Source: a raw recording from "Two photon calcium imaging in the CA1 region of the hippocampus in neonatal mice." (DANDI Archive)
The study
The authors image CA1 in awake, head-fixed mouse pups 5 to 12 days old while recording their spontaneous movements. They ask how the activity of pyramidal cells and inhibitory interneurons relates to the pup's own movements, and whether this changes with age.

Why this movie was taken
It is one of many sessions collected across pups and ages, not chosen for what it shows, and may be uneventful. It shows the CA1 pyramidal cell layer of a wild-type postnatal day 7 pup, unanaesthetised, with no stimulus given. GCaMP6s (grey, brighter when calcium rises) was delivered by ventricular virus injection at birth and is expressed in both pyramidal cells and interneurons; no second marker separates them. Single panel, 1 µm per displayed pixel (nominal), about 344 x 342 µm. The 59.4 s excerpt has 169 frames about 0.35 s apart, each averaging 3 raw frames (about 8.5 Hz), so faster changes are blurred. Twitches were recorded at 7.8, 20.5 and 46.0 s; the body is not shown. The authors corrected motion, but movement can still shift the focal plane and change brightness. Contrast is fixed; bleaching is uncorrected.

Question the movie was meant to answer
When and where does fluorescence change in the CA1 field, in how many cells, and do the changes have any relation in time to the twitches?

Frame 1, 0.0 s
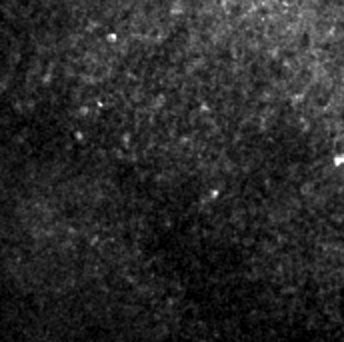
The field is a sheet of immature CA1, where densely packed pyramidal cell bodies lie among scattered GABAergic interneurons, with their dendrites and axons forming the neuropil between them. When a neuron fires, calcium enters through voltage-gated channels and binds GCaMP6s, which brightens over a few hundred milliseconds and fades over a second or more, so a burst outlasts the spikes that caused it. In other work on the first postnatal week, CA1 is mostly quiet between brief synchronous bursts, many of which follow twitches as sensory feedback from the moving limb reaches the hippocampus. Perisomatic inhibition is still maturing at this age and later helps to uncouple CA1 from self-motion. The recording tests whether this P7 network responds to three spontaneous twitches.

At the start, well before the first twitch, the network shows no widespread activation: most somata barely stand out from the neuropil, and only about ten compact profiles, several of them soma-sized at roughly 8–10 µm, are clearly brighter. These may be neurons in a calcium transient, or cells with high resting calcium or strong expression; one frame cannot decide. The smallest bright spots could be processes. The more luminous neuropil in one corner probably reflects uneven expression or depth.

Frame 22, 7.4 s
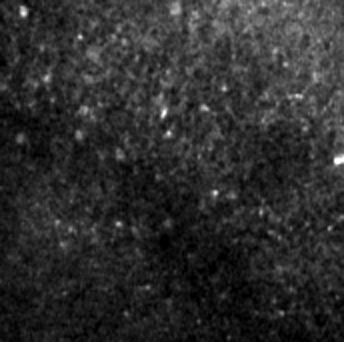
Before the first twitch, CA1 neurons fire sparsely and then recruit one another loosely, so this is internally generated or otherwise twitch-independent activity. One soma that was bright at the start fades within about 1.4 s and is nearly gone by 2.5 s. Another is bright at 1.4 s, weak at 2.5 s and lost by 3.5 s, as expected for GCaMP6s clearing calcium after a brief burst.

After a quiet point near 3.5 s, some two to three dozen scattered small profiles brighten between about 4.6 and 6.0 s, and the mean signal of the field peaks near 6.0 s, almost 2 s before the twitch. About a third come on together at 4.9 s, including an elongated profile; others follow, including a soma near the field's edge that rises from 5.7 to 6.0 s. This is a small, loosely timed event rather than a synchronous burst, and it has partly subsided by 7 s. Some small spots and thin process segments appearing around 4.9 s could reflect a slight focal shift.

The brightest profile and two others persist throughout, more consistent with high resting calcium or strong expression than with single transients.

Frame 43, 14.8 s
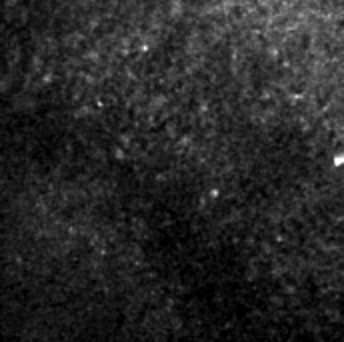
The first twitch, at 7.8 s, is followed within about a second by a brief rise in activity across CA1, on top of the loose firing already under way. Between 8.1 and 8.8 s some 15–25 profiles switch on, including a neuron high in the field at 8.1 s and one low in the field by 8.5 s, and somata and neuropil brighten together in nearly every part of the field. The rise peaks at 8.8 s, 1.0 s after the twitch, and decays over about 3 s, as GCaMP6s would after a short burst. This fits sensory feedback from the movement; in neonatal rats, stimulating the body surface evokes hippocampal bursts after about 0.2 s in roughly a third of trials (PMC10217913). One event cannot exclude coincidence. Movement blurs detail at 8.1 s, but the rise outlasts it by seconds, so blur alone does not explain it.

The elongated profile and the soma near the field's edge fade through this rise, so not every cell joins. A short diagonal row of profiles comes on at 8.8–9.2 s. Later onsets look independent: a soma on the opposite side at 11.3 s, another cell at 12.4 s, and what is probably the same neuron high in the field again at 12.7 s, with no recorded twitch.

Thin processes in the luminous corner stand out at 11.3–13.4 s, perhaps active neurites or a focal shift. By 14.8 s most transients have decayed, leaving CA1 quieter.

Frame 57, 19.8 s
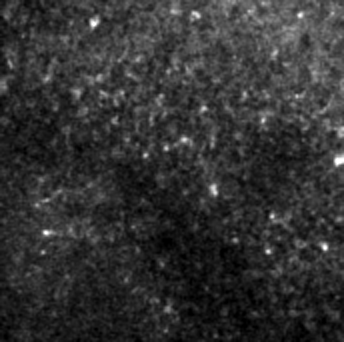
CA1 stays quiet for about three seconds, then recruits many neurons together, the broadest activation so far. From 15.6 to 18.0 s only a few cells signal: the neuron high in the field loses its remaining calcium, and a dim pair of somata is faintly active at 17.3–18.0 s. Recruitment starts at about 18.4 s with a few profiles, accelerates from 19.1 s, and by 19.8 s some 25–35 are newly bright across the field, including a soma near the upper edge from 19.4 s and a row of three near the centre at 19.8 s. The neuropil brightens throughout the field at the same time, so axons and dendrites probably share the activity.

This rise begins about 2 s before the twitch recorded at 20.5 s, so feedback from that twitch cannot have started it. Recurrent or entorhinal input could have ignited a spontaneous burst, or a smaller unscored movement could have come first.

Some of the change may be a focal shift: thin neurites appear on one side, the persistent central profile changes shape and one small persistent spot disappears. Yet the brightest cell holds steady, and the staggered growth over more than a second favours real firing in at least part of the population.

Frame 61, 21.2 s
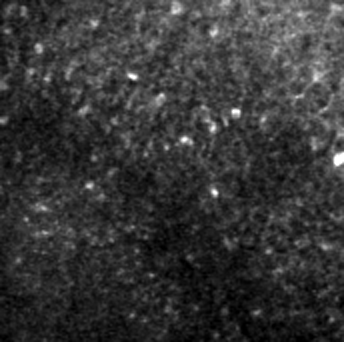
Around the second twitch, CA1 reaches the crest of the recruitment already under way while the set of firing neurons changes, so recruitment straddles the movement. The signal of the whole field, neuropil included, climbs only a little further after the twitch and peaks at 21.2 s, 0.7 s later. Some cells start beforehand: a compact soma in the upper field is bright by 20.2 s, when a soma near the top edge and a cell in the luminous corner are also brightening. A round soma right of centre appears at 20.5 s and strengthens by 20.9 s, as its neighbour brightens. Another, toward the upper left, joins by 20.9 s. These later onsets fit twitch feedback, but they could equally be the tail of the burst already under way; the 20.5 s onset is too close to the twitch to order.

Meanwhile, several cells active at 19.8 s fade, including those low in the field and two of the central row.

By 21.2 s the corner cell shows branching processes, perhaps an interneuron whose dendrites fill with calcium. However, softened detail at 20.9 s and enlargement of the brightest soma suggest a focal shift, which could also expose those branches.

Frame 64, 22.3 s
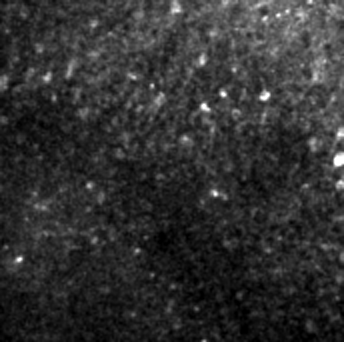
CA1 activity passes to a new, smaller set of neurons 1.1–1.8 s after the second twitch, while earlier responders clear their calcium. A soma low on the left brightens abruptly at 21.6 s. Two cells right of centre strengthen from 21.6 to 21.9 s, a neighbour beside them flares only at 22.3 s, and two profiles flanking the brightest soma appear at 21.9 and 22.3 s. Such staggered onsets favour real firing over a single focal shift. They could be delayed recruitment through immature recurrent circuits, but these lags are long for direct twitch feedback, and ongoing spontaneous firing would look similar.

The round soma that lit up around the twitch fades to a ring, probably because GCaMP is largely excluded from the nucleus, and its neighbour also dims. The corner cell's branches vanish by 21.9 s while its body remains visible; thin dendrites may clear calcium faster than the soma, or the focal plane may have shifted back, so its interneuron identity stays unproven.

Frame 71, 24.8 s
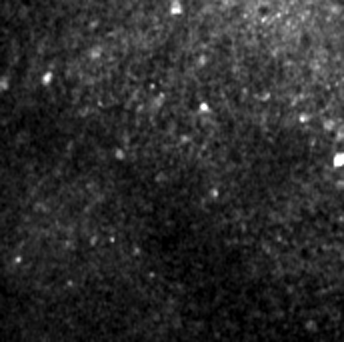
CA1 winds down from the burst that straddled the second twitch and returns to sparse, asynchronous firing. The two active cells right of centre clear their calcium gradually: the smaller is lost by about 24.0 s, while the larger stays bright to 23.0 s, then shrinks to a crescent, as expected if GCaMP is excluded from its nucleus. This smooth decline over 1–2 s fits extrusion and buffering after firing better than a sudden focal shift. The low-left soma and the profiles flanking the brightest cell also dim.

A few other neurons fire meanwhile. A soma in the upper field peaks at 22.6–23.0 s and then decays; one toward the upper left strengthens until about 24.0 s. Another on the right is newly bright by 24.0 s, with a fainter neighbour at 24.8 s. Occurring 2–4 s after the twitch, these scattered onsets are probably spontaneous. Small spots and a dim soma that also emerge by 24.0 s could partly reflect a slight focal change.

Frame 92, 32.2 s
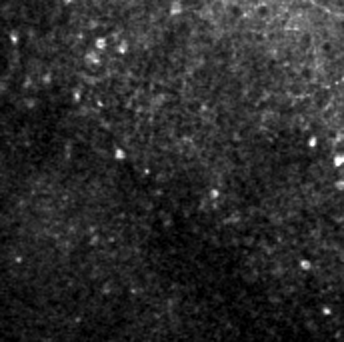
With no twitch recorded, CA1 stays sparsely active and then recruits neurons across the field from about 30 s, supporting spontaneous drive. First, two neighbouring cells beside the brightest soma are active: the smaller rises modestly at 25.5 s, and both are strongly lit at 27.2 s. The larger decays to a ring by 29.7 s and is nearly gone by 31.1 s. The smaller dims, rebrightens at 29.3–29.7 s, fades, then rises again by 31.8–32.2 s. It is probably firing repeated bursts, and the pair's divergence argues against a shared focal artefact.

Meanwhile, the central soma and another at upper left lose most of their signal by about 28.3 s, as expected for calcium clearance. The low-left soma rises again from about 29 s, and over 30.1–31.1 s some 15–25 profiles come on, with the signal of the field peaking at about 30.8 s, well below the crest around the second twitch. One cell of an upper-left cluster is active at 30.1 s; a second flares at 30.8 s, and as it dims the first and a third strengthen by 31.8–32.2 s. Two low-right cells activate, one at 30.8–31.1 s and the other by 31.5 s. Such local, staggered recruitment could reflect shared input or immature recurrent coupling. The beaded process and fine neurites toward the luminous corner may be active axons or dendrites, or shifted focus.

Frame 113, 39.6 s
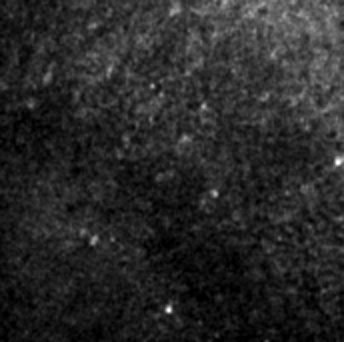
CA1 falls nearly silent after the 31–32 s recruitment, with no twitch recorded. The upper-left cluster and both low-right cells dim sharply by 33.2 s and are mostly lost by 34.6 s, as expected if brief firing stops and calcium is pumped out. A slight focal shift could add to so shared a drop, but the brightest cell and the left-of-centre soma stay bright through it. Between about 34.6 and 38.2 s almost no new somata activate. Such pauses are typical of the first postnatal week, probably reflecting weak ongoing excitatory drive or recovery after the burst.

The left-of-centre soma fades only from 36.1 s and is nearly gone by 39.6 s. It probably kept firing longer than its neighbours, since its calcium outlasts theirs by several seconds. The beaded process remains until about 38.2 s, so it did not simply follow the somatic burst.

By 39.6 s activity restarts sparsely: a soma low in the field is newly bright, and a small lower-left pair strengthens after a faint signal at 38.2 s. More than six seconds before the next twitch, this is probably spontaneous.

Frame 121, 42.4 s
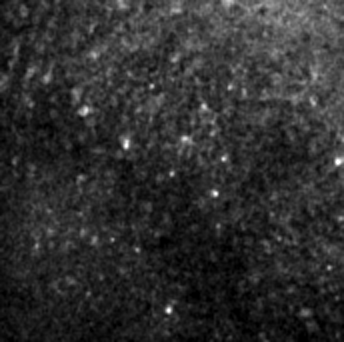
CA1 comes out of its pause and recruits some 10–20 small profiles across the field within about a second, 4–5 s before the next recorded twitch, so that twitch's feedback cannot be the cause. Until 41.0 s activity stays local: the lower-left pair becomes a short row of three as a neighbour and a small spot brighten at 40.0 s, and then the pair dims by 42.4 s.

From 41.4 s recruitment spreads. A soma in the upper field flares and is already fading at 42.4 s, while one at upper left rises at 41.4 s and keeps climbing. A left-of-centre soma strengthens from 42.1 to 42.4 s; it lies just over 10 µm from the cell that fell silent by 39.6 s, which stays dark, so even close neighbours do not fire together. Others right of centre and low on the right join by 42.1 s. These divergent time courses favour spontaneous firing, perhaps spread by immature recurrent input. A focal shift may contribute, because the soma low in the field dips at 41.4–42.1 s and then recovers, though it could also have fired again.

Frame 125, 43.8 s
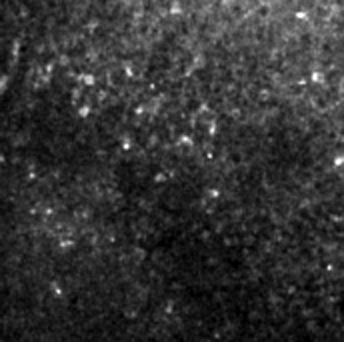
The recruitment that began at 41.4 s keeps spreading as CA1 neurons join in sequence while earlier ones clear their calcium, so this is a rolling wave of firing rather than one synchronous burst. At 42.8 s an elongated soma in the upper field switches on, its tapering end probably a proximal dendrite, and the central soma brightens into a crescent that peaks by about 43.1 s and then dims. A rounded upper-left soma and a lower-left cell follow at 43.5 s, while a cell toward the luminous corner builds from 43.1 to 43.8 s. Several more small profiles join by 43.8 s. Meanwhile the soma low in the field declines steadily and the left-of-centre soma begins to fade.

These onsets precede the 46.0 s twitch by over 2 s, so they are probably spontaneous, perhaps passed along by immature recurrent or shared input. Small spots that flicker between frames may reflect slight focal motion, but the persistent bright cells hold steady.

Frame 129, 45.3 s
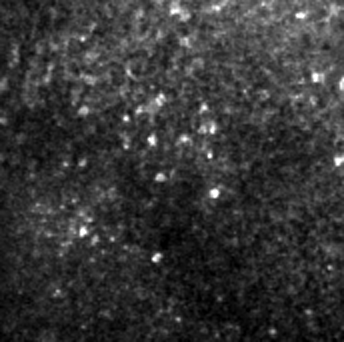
CA1's rolling recruitment continues into the second before the third twitch, with new neurons firing as earlier ones clear their calcium. A central soma starts to brighten at 44.2 s, is strong by 44.5 s and then holds. The persistently bright central cell also steps up between 44.2 and 44.5 s and stays raised, so its calcium is not fixed and it is probably firing too. By 44.5 s a cell right of centre fills out, a soma at the right edge switches on, and a neighbour appears beside an already active profile. A lower-left cell builds from 44.5 to 45.3 s, and a soma below the centre is faint at 44.9 s and bright by 45.3 s. Meanwhile the elongated upper soma and the two rounded upper-left somata dim.

All these onsets precede the 46.0 s twitch, so its feedback cannot drive them. They probably reflect spontaneous recurrent or shared input, although a smaller unscored movement or activity linked to generating the twitch remains possible. Several changes coincide at 44.5 s, and small lower-left spots emerge at 44.9 s, so slight focal motion may contribute; the continued, staggered rises favour firing.

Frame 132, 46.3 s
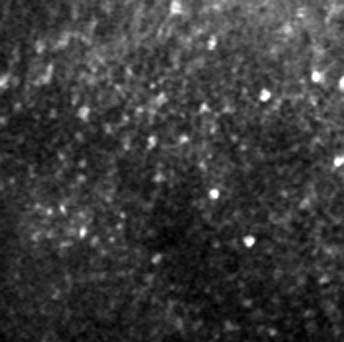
CA1 activity is still climbing when the third twitch comes, and it climbs further across it: new neurons switch on faster than earlier ones clear their calcium, and the neuropil brightens with them. A soma in the upper right jumps from near background to bright at 45.6 s, ahead of the twitch, and stays bright, so twitch feedback did not start it.

Below and to the right of the bright central cell, another soma appears as a ring at 46.0 s, as expected for GCaMP in the cytoplasm around a nucleus, then brightens and fills in by 46.3 s. Its onset is too close to the twitch to order. A soma in the upper field is faint at 46.0 s and bright at 46.3 s, compatible with rapid sensory feedback but equally with spontaneous firing.

The pair right of centre, the central soma and the soma below it fade, so cells leave the active set even as it grows overall. Softer, streaked neuropil at 46.3 s suggests movement shifted the focus, which may exaggerate these losses, although the bright central cell holds steady and some dimming began earlier.

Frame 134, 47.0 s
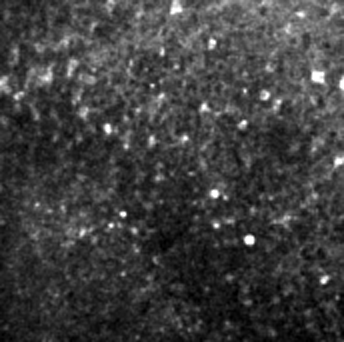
CA1 reaches the strongest and broadest activation so far 0.7–1.0 s after the third twitch. On top of the slow build-up that preceded the twitch, the signal steps up between 46.3 and 46.7 s across almost the whole field, neuropil included, and some 25–45 profiles come on between 46.3 and 47.0 s, more than in any earlier second. A soma in the upper left and another in the upper field, right of centre, switch on by 46.7 s and remain bright at 47.0 s. A small profile left of centre brightens with them, and by 47.0 s a small spot below centre and a cell low on the right have strengthened. The timing fits twitch feedback and its recurrent spread, boosting a network that was already active, and it matches the lag after the first twitch. The crest of the spontaneous build-up could still have fallen here by chance.

A few neurons are clearing calcium: a soma in the upper right dims steadily to a ring, consistent with weak nuclear GCaMP, and several lower-left profiles fade.

A focal shift probably adds to the change. Elongated profiles in the upper left, dark soma-like gaps in the neuropil and a branched process on the right emerge together. The abrupt somatic onsets are better candidates for firing, though movement into focus remains possible.

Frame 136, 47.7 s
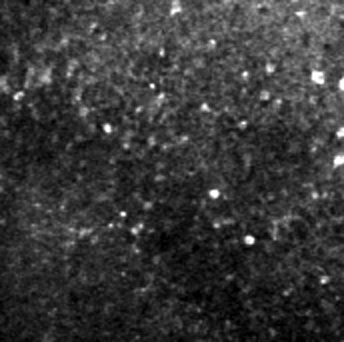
CA1 passes its peak and recruitment nearly stops 1.4–1.7 s after the third twitch: few new neurons join while the signal of the whole field begins to fall steeply, as calcium clears from the many cells active around the twitch. The last joiners lie mainly toward the right side. A soma at the right edge goes from background to bright by 47.4 s and holds. The already active cell below it strengthens, with a short process filled toward the neuropil. A small cell farther down flares at 47.4 s and dims slightly by 47.7 s, as a faint neighbour appears. In the upper right, one small profile switches on at 47.4 s and a nearby soma builds to the same time.

These lags are long for direct twitch feedback; local recurrent input or spontaneous firing is more likely, and shared drive could explain the clustering. A sudden end to recruitment could reflect feedback inhibition or depressed excitatory synapses, which calcium signals alone cannot separate.

The ring-like upper-right soma, the cell low on the right and the upper-field soma that lit up by 46.7 s keep dimming. The branched process changes shape, so residual focal motion may contribute, but the persistent bright cells hold steady.

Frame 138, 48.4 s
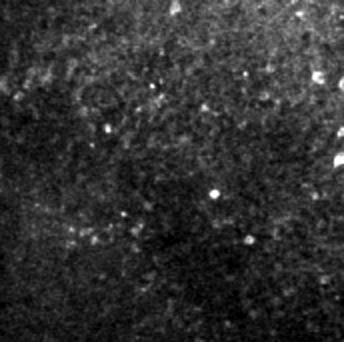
CA1 winds down about 2 s after the third twitch, as most recently active neurons clear their calcium and few new ones fire. On the right, the large edge cell stays bright, but the recently recruited soma above it weakens slightly and the faint neighbour of the small cell farther down fades. The low-right cell also keeps dimming. Several small upper-field profiles sink toward the neuropil, while a cell right of centre is still visible at 48.1 s and nearly lost by 48.4 s. These unequal declines fit calcium extrusion after bursts that ended at different times.

The main exception is a lower-left group, where two or three small profiles strengthen by 48.1 s and remain visible. Their lag makes direct twitch feedback unlikely; spontaneous or shared local input is more plausible. Neuropil outlines in the upper left change and partly return, so focal motion may exaggerate some losses, but the persistent central cell holds steady.

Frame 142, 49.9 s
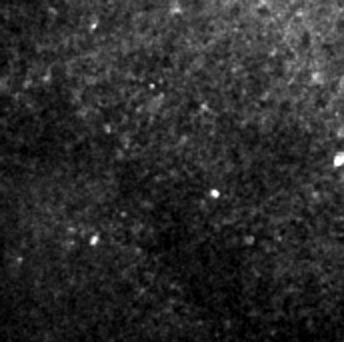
CA1 sinks back toward quiet 2.4–3.9 s after the third twitch, because most of the neurons recruited around and after it have stopped firing and are clearing calcium. The soma below and to the right of the bright central cell, which lit up at 46.0 s, loses most of its signal, passing through a ring by 49.1 s. The upper-right soma fades steadily from a bright ring to a faint patch, as do two smaller edge cells and the left-of-centre soma. This gradual decay over about 1.5 s fits calcium extrusion better than an abrupt focal jump, while the large edge cell and the bright central cell stay bright.

Only a few cells go the other way. One lower-left soma climbs to a strong signal by 49.9 s as its neighbours dim, so that group did not keep firing together. A small upper-left cell flares at 49.9 s. Both are probably spontaneous. Thin neurites near the luminous corner stand out at 49.5 s and then weaken, so they may be active axons or dendrites, or a brief focal shift.

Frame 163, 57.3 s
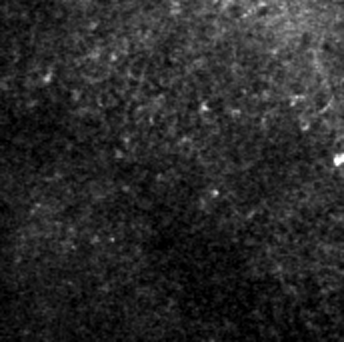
CA1 falls into its second long pause, 4–11 s after the third twitch, with only isolated neurons firing and no recruitment across the field. The lower-left soma decays progressively from 50.9 s and is barely visible by 54.8 s, while the small upper-left cell stays bright to 50.9 s and then fades, as expected for calcium clearance once firing stops. One upper-field soma is bright at 53.7 s, weak at 54.8 s and lost by 55.9 s, a lone transient that its neighbours do not share. By 57.3 s a cell right of centre and another at upper left brighten modestly, probably spontaneously.

The bright central cell dims gradually from about 50.5 s and by 54–55 s is back near the level it had before its step at 44.5 s. It therefore probably carried a sustained calcium rise for six or more seconds, through and beyond the third twitch, rather than a fixed high signal, although some focal drift may add to the loss. A curved process, a short bright segment and a ring-like soma emerge on the right by 52.3–53.7 s and persist, which favours slow focal drift over firing there. The edge cell stays bright.

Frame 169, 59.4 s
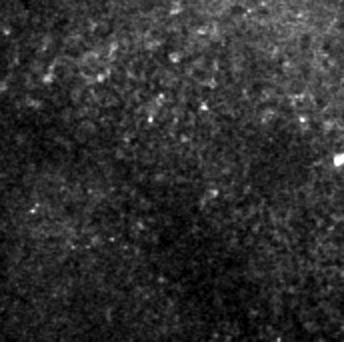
CA1 ends its second long pause with another scattered recruitment, about 12–13 s after the last recorded twitch, so this firing is probably spontaneous. One upper-left soma leads: it jumps from background to bright at 58.0 s, stays strong through 58.7 s and dims by 59.4 s, a lone transient at GCaMP6s speed. Several others follow at 58.7 s, including a soma in the upper field, a cell at the left edge, a left-of-centre profile and one on the right. An elongated upper-left process also brightens. A small lower-left pair strengthens only by 59.4 s, when the signal of the field is still rising, so the size of this event is unknown.

The shared step at 58.7 s and loss of the curved process on the right suggest that focus moved too, but the lead soma's separate rise and decay favour firing.

Across the recording, every broad recruitment began before a twitch or without one, so this P7 network clearly activates on its own. Yet the three highest peaks of the field came 0.7–1.0 s after the three twitches, so sensory feedback may add to, or coincide with, activity already under way. Three twitches cannot settle which.

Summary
CA1 at this age is an immature network in which brief bursts of firing let calcium into neurons; GCaMP6s then brightens quickly and fades over a second or more. Over the minute, quiet periods with sparse firing alternated with broad recruitments that built up over one to several seconds, with neurons joining in turn rather than all at once. A loose recruitment at 4.6–6.0 s was followed by a second, field-wide rise that peaked at 8.8 s, after the 7.8 s twitch. The next began at about 18.4 s, brought on some 25–35 profiles by 19.8 s, and peaked at 21.2 s, after the 20.5 s twitch. A smaller recruitment from 30 s gave way to near silence at 34.6–38.2 s. From 41.4 s neurons joined in sequence, and activity reached its maximum at 46.7–47.0 s, after the 46.0 s twitch, then fell by about 50 s. A second pause ended with recruitment from 58 s. Most somata decayed gradually, as expected for calcium clearance, and the neuropil rose and fell with them. The build-ups were probably driven by spontaneous recurrent or shared input, with twitch feedback possibly adding to them; focal shifts contributed to some changes.

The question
The movie answers this partly. Changes occurred across the whole field, as brief transients in changing sets of neurons, from isolated cells to roughly 25–45 new onsets within a second. Counts depend on the brightness threshold and on focus. The three highest peaks of the field came 1.0, 0.7 and 0.7 s after the three twitches, with clear steps up after the first and third and only a small further rise after the second. But the signal was already raised before each twitch, with recruitment starting at 4.6, 18.4 and 41.4 s, and smaller events began at about 30 and 58 s without a recorded twitch. The timing therefore fits sensory feedback boosting ongoing activity, but three twitches cannot prove it or show what is typical at P7. Blurring in single frames just after the twitches is too short to explain rises that decay over seconds.

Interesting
1. Active membership rotates: of the 25 strongest profiles at 22.3, 42.4 and 47.7 s, any two moments share only three or four, little more than the two expected by chance. CA1 may recruit changing subgroups rather than one fixed assembly; in 10–12-day-old mice, bursts recruit CA1 pyramidal cells almost at random (PMC9762703). I am moderately sure; focal drift could mimic some turnover. Test with motion-checked traces for each cell over a long recording, comparing co-activation with time-shuffled data.

2. Recruitment was under way before all three twitches, and activity then peaked within about a second after them. In the recording of another P7 pup, the field signal likewise began rising about 2–3 s before three of its twitches. A shared brain state, activity linked to generating movement, or smaller unscored movements could explain the early part and sensory feedback the late part; so could chance. My confidence is low. Test by aligning many twitches to high-speed video or EMG, and by asking which part survives when sensory feedback is blocked.

3. The right-edge cell is bright throughout, while the central bright cell steps up at 44.5 s and returns to its earlier level by about 54–55 s. The central cell probably had sustained firing around the largest event; the edge cell could be a tonically active neuron, perhaps an interneuron, or one with high resting calcium or strong expression. I am sure of the time courses, not their cause. Test with an interneuron marker and targeted electrical recording.

